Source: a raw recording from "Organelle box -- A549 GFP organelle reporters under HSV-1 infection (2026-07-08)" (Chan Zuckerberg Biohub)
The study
Live A549 human lung adenocarcinoma cells, each well carrying one GFP-tagged organelle marker, were left uninfected or infected with mCherry-tagged herpes simplex virus 1 (HSV-1) at MOI 3 and imaged on a spinning-disk confocal.

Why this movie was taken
It is one of 18 uninfected control fields (wells A1, D1) for this marker, for comparison with 32 infected fields (wells B1, C1). It was not chosen for any event and may be uneventful. Four panels show one field: top left, GFP-SEC61B, an endoplasmic reticulum marker (maximum projection, which may not span the whole cell depth); top right, label-free phase, one plane; bottom left, the virus's mCherry channel, one plane; bottom right, Hoechst (DNA), one plane. There are 7 frames, at 0, 3, 6, 9, 12, 15 and 18 h after virus was added to the infected wells; 0.351 µm per pixel. Cells can move, divide or detach unseen between frames. Fluorescence is reduced in size, shown at fixed contrast with gamma 0.7, and the brightest parts can saturate. Bleaching, drift and focus are uncorrected. Fields of one well may overlap and are not independent replicates.

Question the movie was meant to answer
Without infection, what do the ER marker, cell shape, cell number and nuclei look like over 18 h, and does anything change?

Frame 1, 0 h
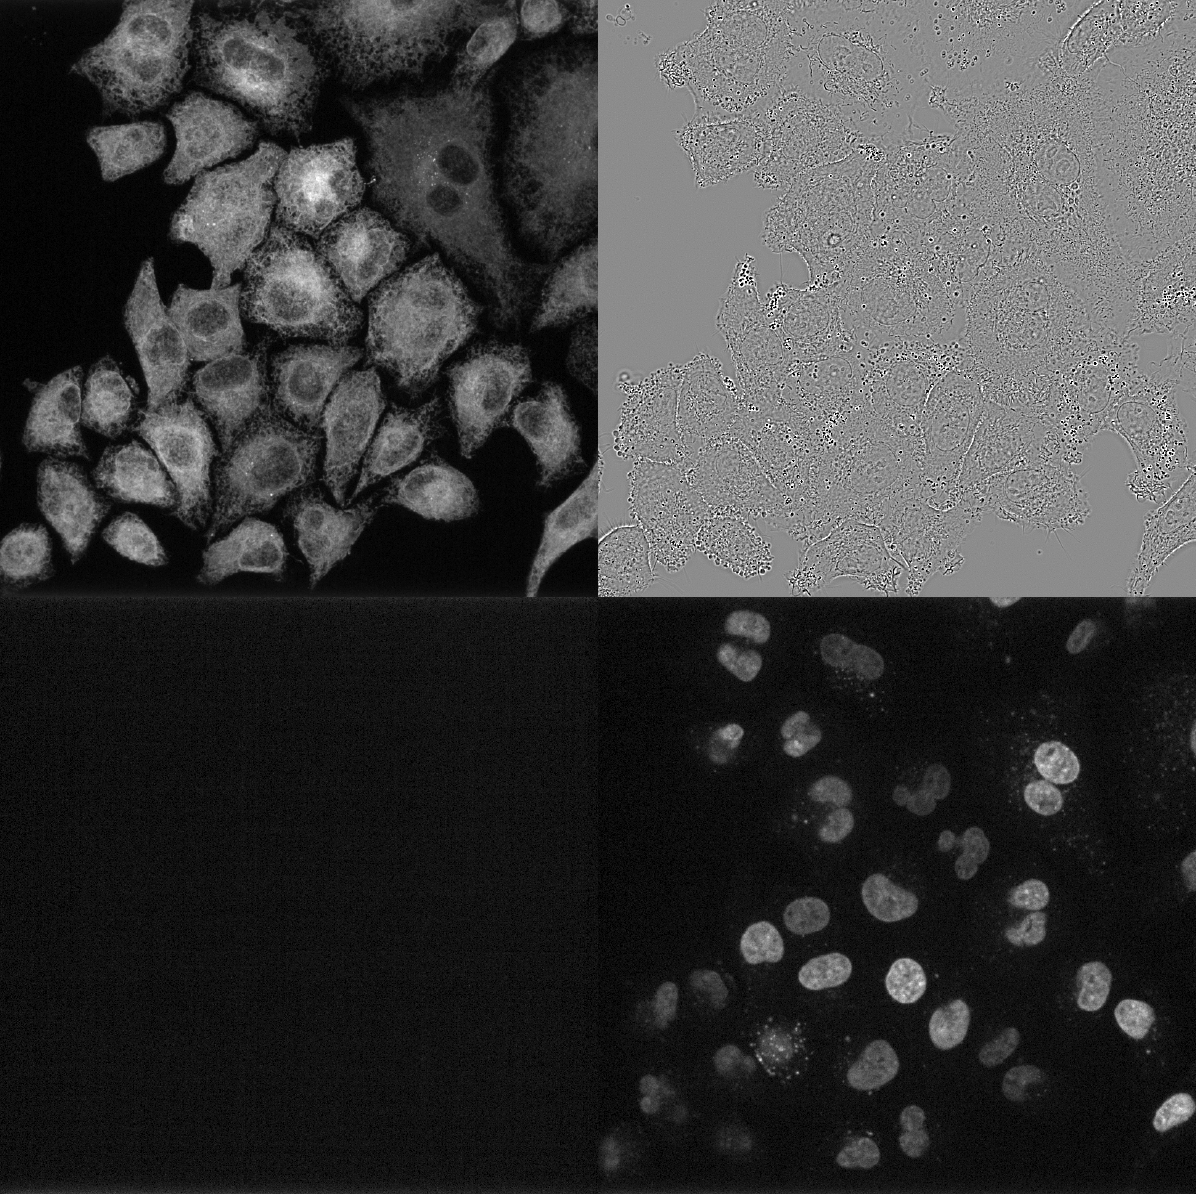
The cells are A549 lung adenocarcinoma cells, an epithelial line that grows in spreading, adherent islands. GFP-SEC61B is a tail-anchored subunit of the Sec61 translocon, through which ribosomes feed secretory and membrane proteins into the ER, so it marks the ER membrane and the nuclear envelope continuous with it. HSV-1 replicates in the nucleus, buds through that envelope and makes its glycoproteins in the ER; this uninfected well shows what the same compartments do without it.

At 0 h the ER looks intact: it is dense around the nuclei, rims many of them, and opens into a lacy, probably tubular network toward the cell edges. Marker level varies, with very large, dim cells beside smaller, brighter ones, probably through differences in expression and in how thinly the cells spread. The cells are flat and attached, with open substrate beside the island, and the virus channel shows no signal above background.

The nuclei are not uniform. Several cells hold two nuclei, including a giant cell, which suggests past failed cytokinesis. Others hold one lobed nucleus, which could come from mis-segregation, from the way nuclei re-form after any mitosis, or from contractile force. This population thus carries irregular nuclei without virus. Hoechst specks outside some nuclei could be dye in lysosomes, or DNA fragments. I see no clear mitotic figure, but two compact cells beyond the giant, separated by a dark seam, may be recent sisters.

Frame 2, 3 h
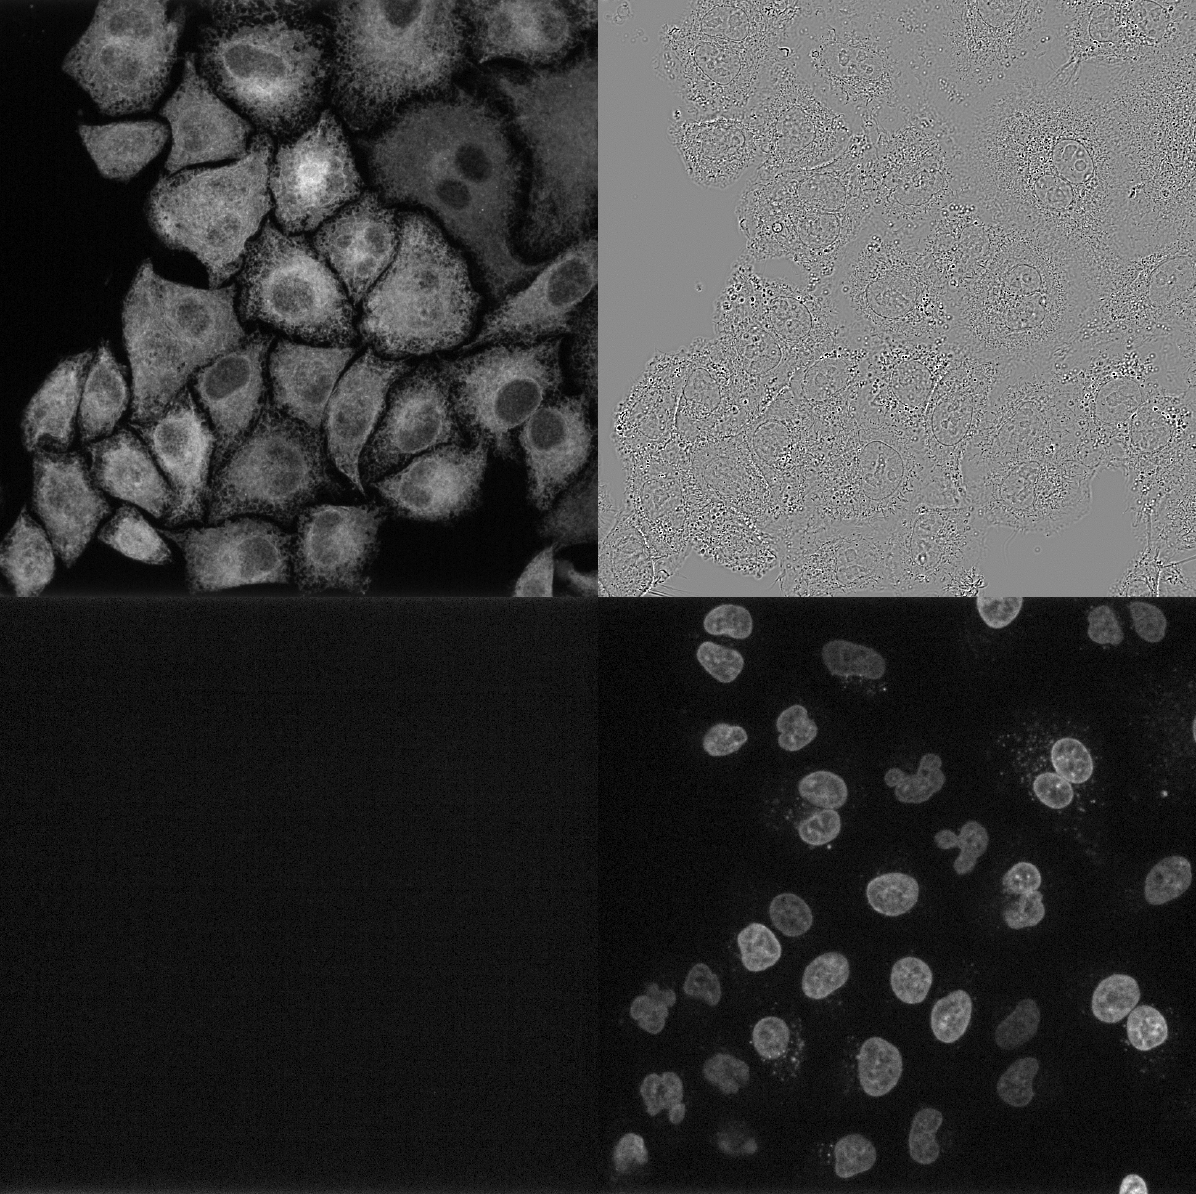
Between 0 and 3 h the cells keep spreading and rearranging as a motile epithelial island. Cells along the lower and right sides broaden into open substrate and against their neighbours, and a cell moves in from the right edge. This is probably actin-driven lamellipodial spreading; flatter cells would also explain why more nuclei look sharp, although a focus shift could do the same. The ER spreads with the cells, still dense around the nuclei and lacy at the margins, with no sign of collapse or fragmentation.

A binucleate cell may have formed beyond the giant. The two compact cells there, separate at 0 h, are replaced by one broad ER territory with two nuclei and dense ER between them. If they were sisters still joined by a bridge, a regressing furrow would do this; sisters flattening over each other would look similar. At the left margin, two cells likewise share one continuous ER outline over two nuclei; those cells were well spread and clearly separate before, so overlap in the projection is likelier than fusion.

One nucleus near the top, constricted at 0 h, now looks like a single oval, so a waist need not mean two nuclei. Other lobed nuclei persist, as does the binucleate giant. I see no clear mitosis or death, and the virus channel remains at background.

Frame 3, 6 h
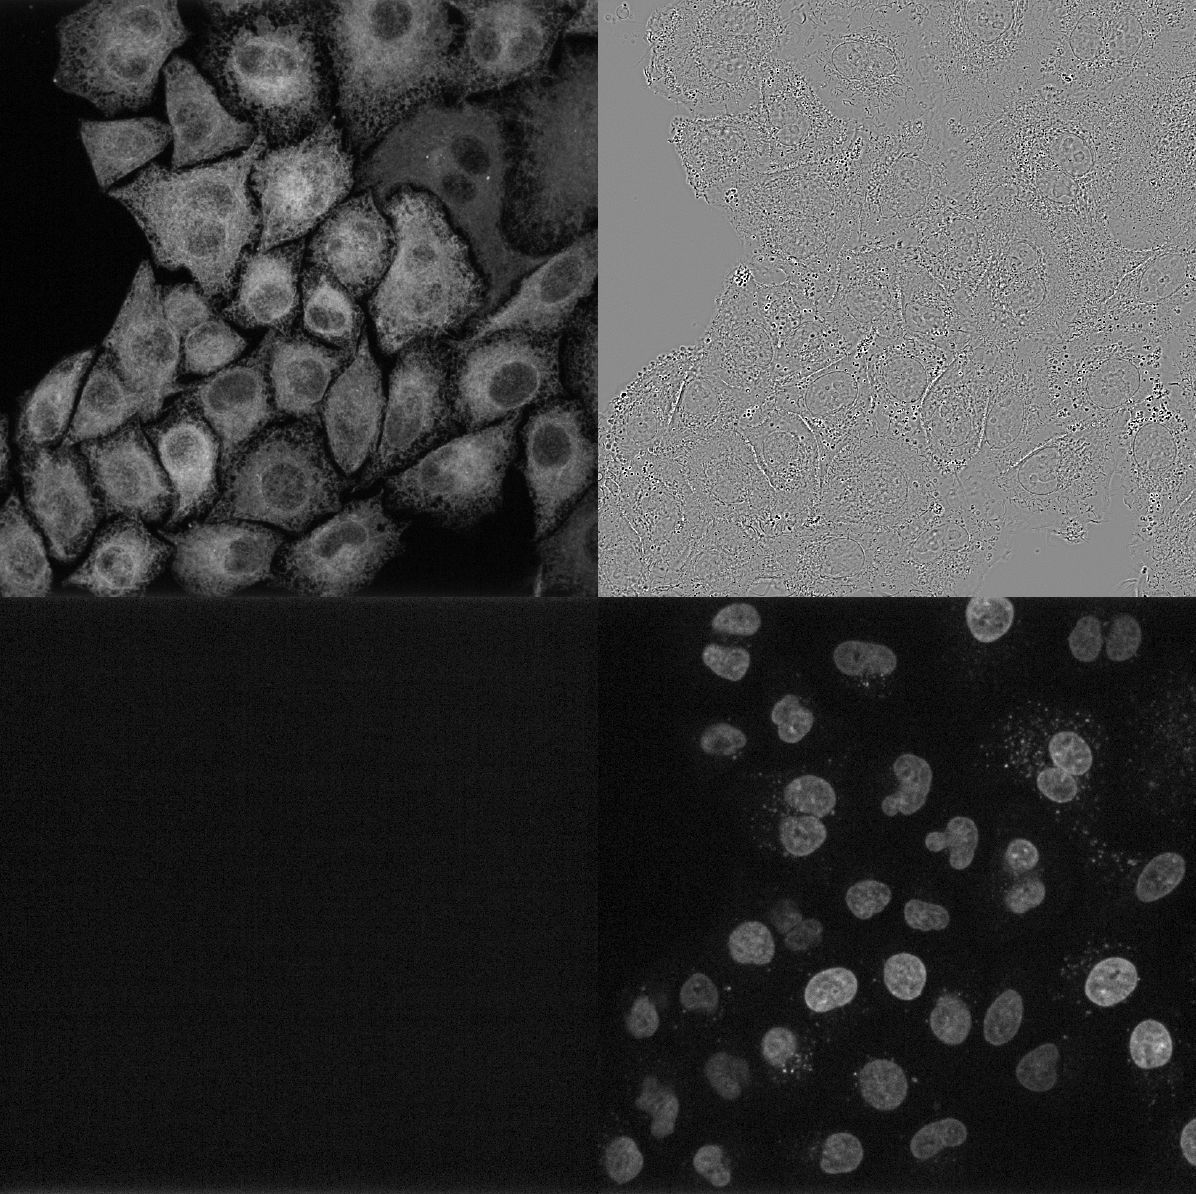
The uninfected population is proliferating: two cells probably divided between 3 and 6 h. Near the island's centre, a broad cell with one large oval nucleus has been replaced by two compact neighbours, each with a smaller nucleus. At the left margin, one of the two nuclei under the shared ER outline has given way to a pair of small cells, while the other nucleus remains in its own cell. This supports overlap rather than fusion at 3 h. Mitosis itself fell between frames, so these are inferred divisions.

Each daughter already has ER around a nuclear envelope, so both were rebuilt or partitioned within 3 h. The left pair's dim Hoechst probably reflects nuclei still sitting above the imaging plane, because the daughters have not flattened yet.

Other cells keep migrating: a gap at the left edge narrows, and two touching nuclei at the lower right separate as their cells part. Lobed nuclei and the binucleate giant persist, the ER stays lacy at the margins, and virus signal remains at background.

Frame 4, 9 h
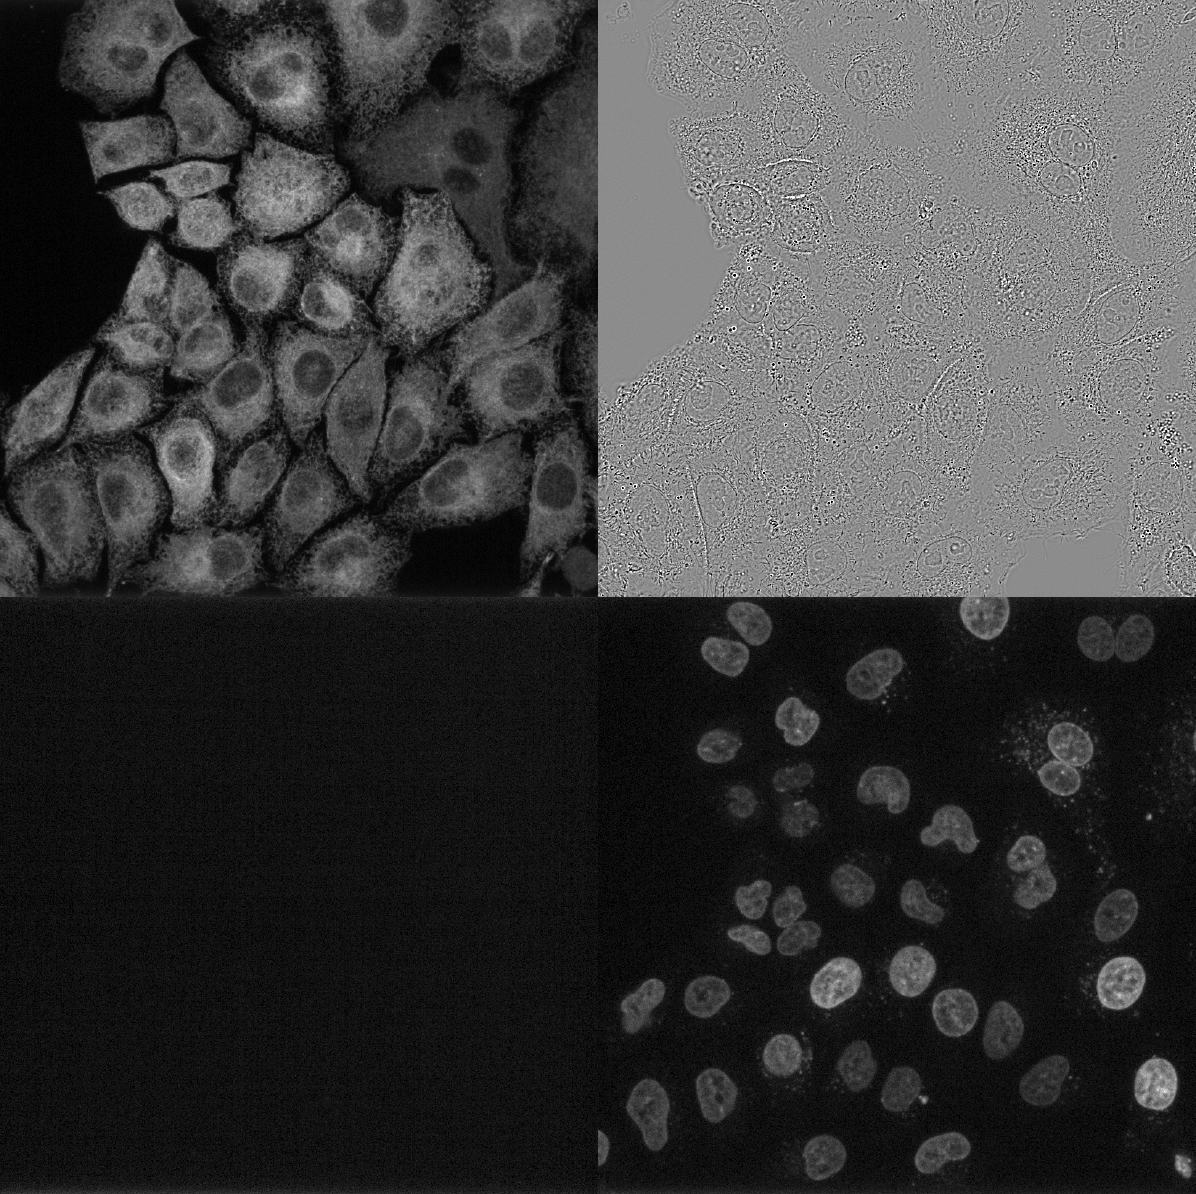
The population keeps proliferating, and one division looks abnormal. At the island's left margin, a broad cell with two nuclei has been replaced by three small, compact cells with one nucleus each, so this is probably a three-way (tripolar) mitosis. Binucleate cells can carry extra centrosomes, and in bronchial epithelial and mesothelial cells multipolar divisions of binucleate cells are a main source of aneuploid daughters (PMC5355243). Two overlapping cells, only one of which divided, would give the same count, but then one cell should have stayed broad with a brighter nucleus; all three are small and their nuclei are similarly dim.

Just below, the undivided neighbour of the 6 h pair has become two small cells, making a cluster of four. Nearer the bottom, a broad cell with a large round nucleus has become two. The older pair's nuclei are now sharper, supporting delayed flattening after division. The cluster's nuclei are notched or lobed although their mothers' were nearly round, so lobes can form as nuclei reassemble. All the new cells have ER around their nuclei.

At the lower right corner, a rounded cell holds a small, bright DNA mass: mitosis or death, not yet distinguishable. The giant and upper-left binucleate cells have not divided, and virus signal stays at background, so none of this needs infection.

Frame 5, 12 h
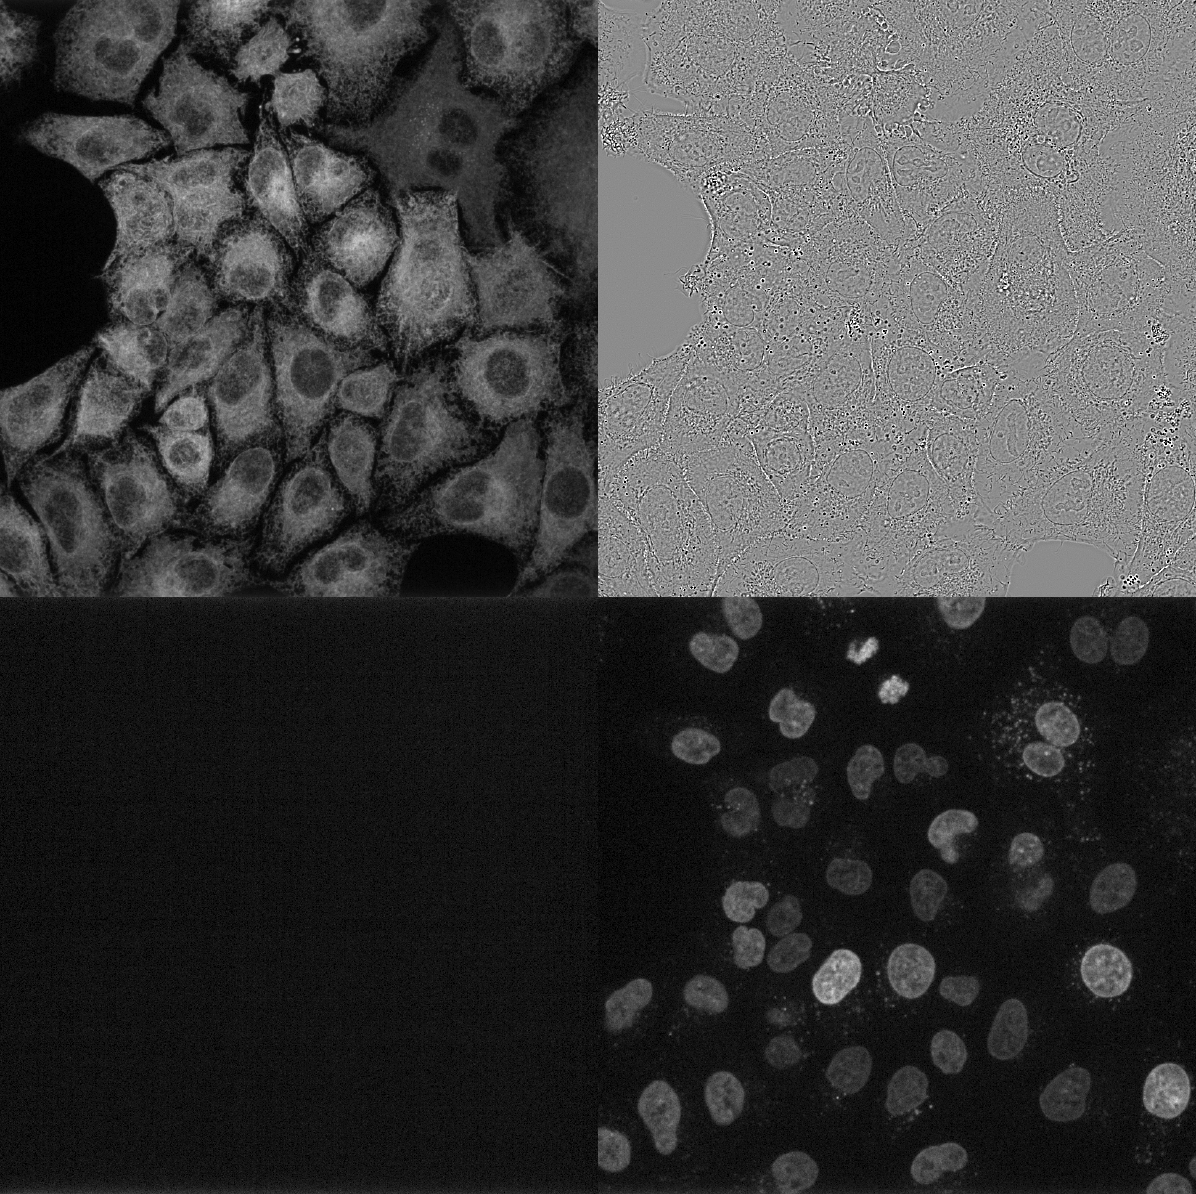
Proliferation continues, and mitosis is now directly visible: near the top, a broad cell has become two small, ER-bright cells, each with compact, condensed DNA and no dark nuclear outline in the ER. The two are already separate bodies, so this is probably telophase, before the nuclei have re-expanded. Three more divisions are inferred, each from one cell replaced by two smaller ones: the broad bright cell beside the trio, the spindle-shaped cell near the centre, and the ER-bright cell at the lower left, below the cluster of four. The first of these mothers had a deeply notched nucleus, and one of its daughters again has a lobed one, so an irregular nucleus does not stop a cell from dividing.

The presumed tripolar trio has flattened, but two of its three nuclei now lie within one ER outline. These two cells had a dark seam between them at 9 h, so a furrow that regressed late would make a binucleate daughter; incomplete cytokinesis is a known outcome of multipolar divisions (PMC10413984). Overlap remains possible.

Cells advance into open substrate, leaving smooth concave free edges, probably actin cables under tension. The bright DNA at the lower right has gone, with interphase nuclei nearby, favouring mitosis without proving it. Virus signal stays at background.

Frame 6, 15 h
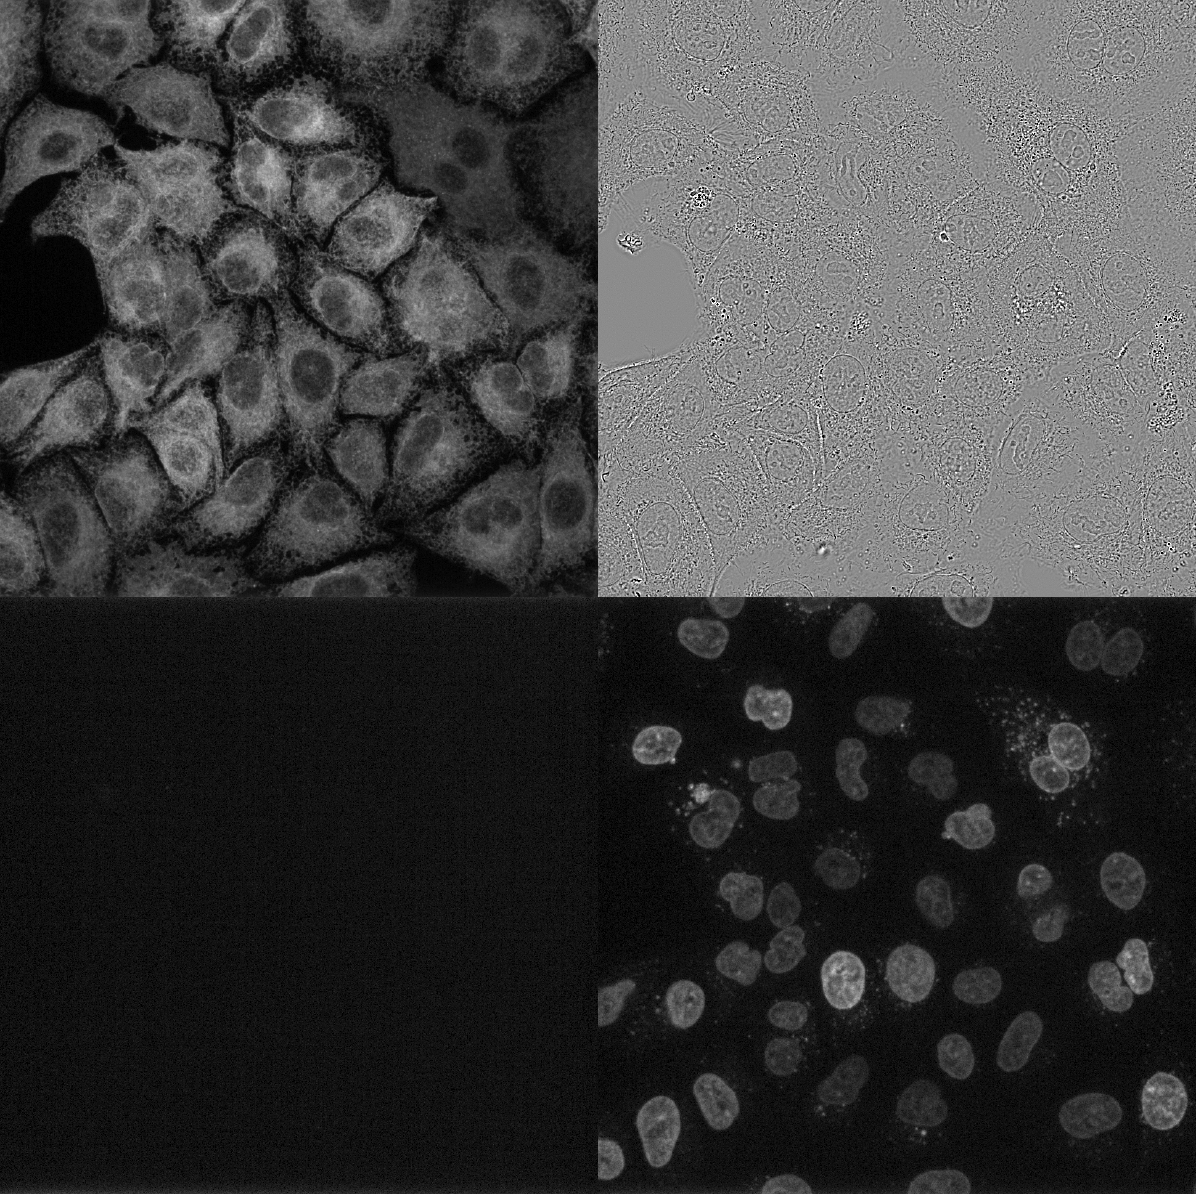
Over these three hours the daughter cells re-enter interphase. The two cells near the top that held condensed DNA at 12 h now have smooth, decondensed oval nuclei with dark outlines in the ER, and both have flattened and moved apart. This confirms a completed mitosis: chromatin has relaxed and ER again outlines each nucleus, as expected once the envelope has re-formed. Earlier small daughters near the centre and lower left have also enlarged as they spread.

At the right, the cell with the large round nucleus has become two adjacent cells, another inferred division. Both daughter nuclei are pinched into two lobes, with ER rimming each lobe, so lobed nuclei can arise from a smooth one at mitotic exit. The two nuclei of the presumed tripolar pair still share one ER outline with no boundary between them, whereas the ER-bright sisters at the lower left keep a visible seam; a binucleate daughter is therefore likelier than overlap.

The third cell of that trio and its upper neighbour advance into the left gap, narrowing it. Bright Hoechst clumps beside the trio cell's nucleus coincide with dense granules that sat at its edge at 12 h, probably debris on or inside it, though dying material is possible. The giant remains binucleate and undivided; the ER stays lacy at the margins, and virus signal remains at background.

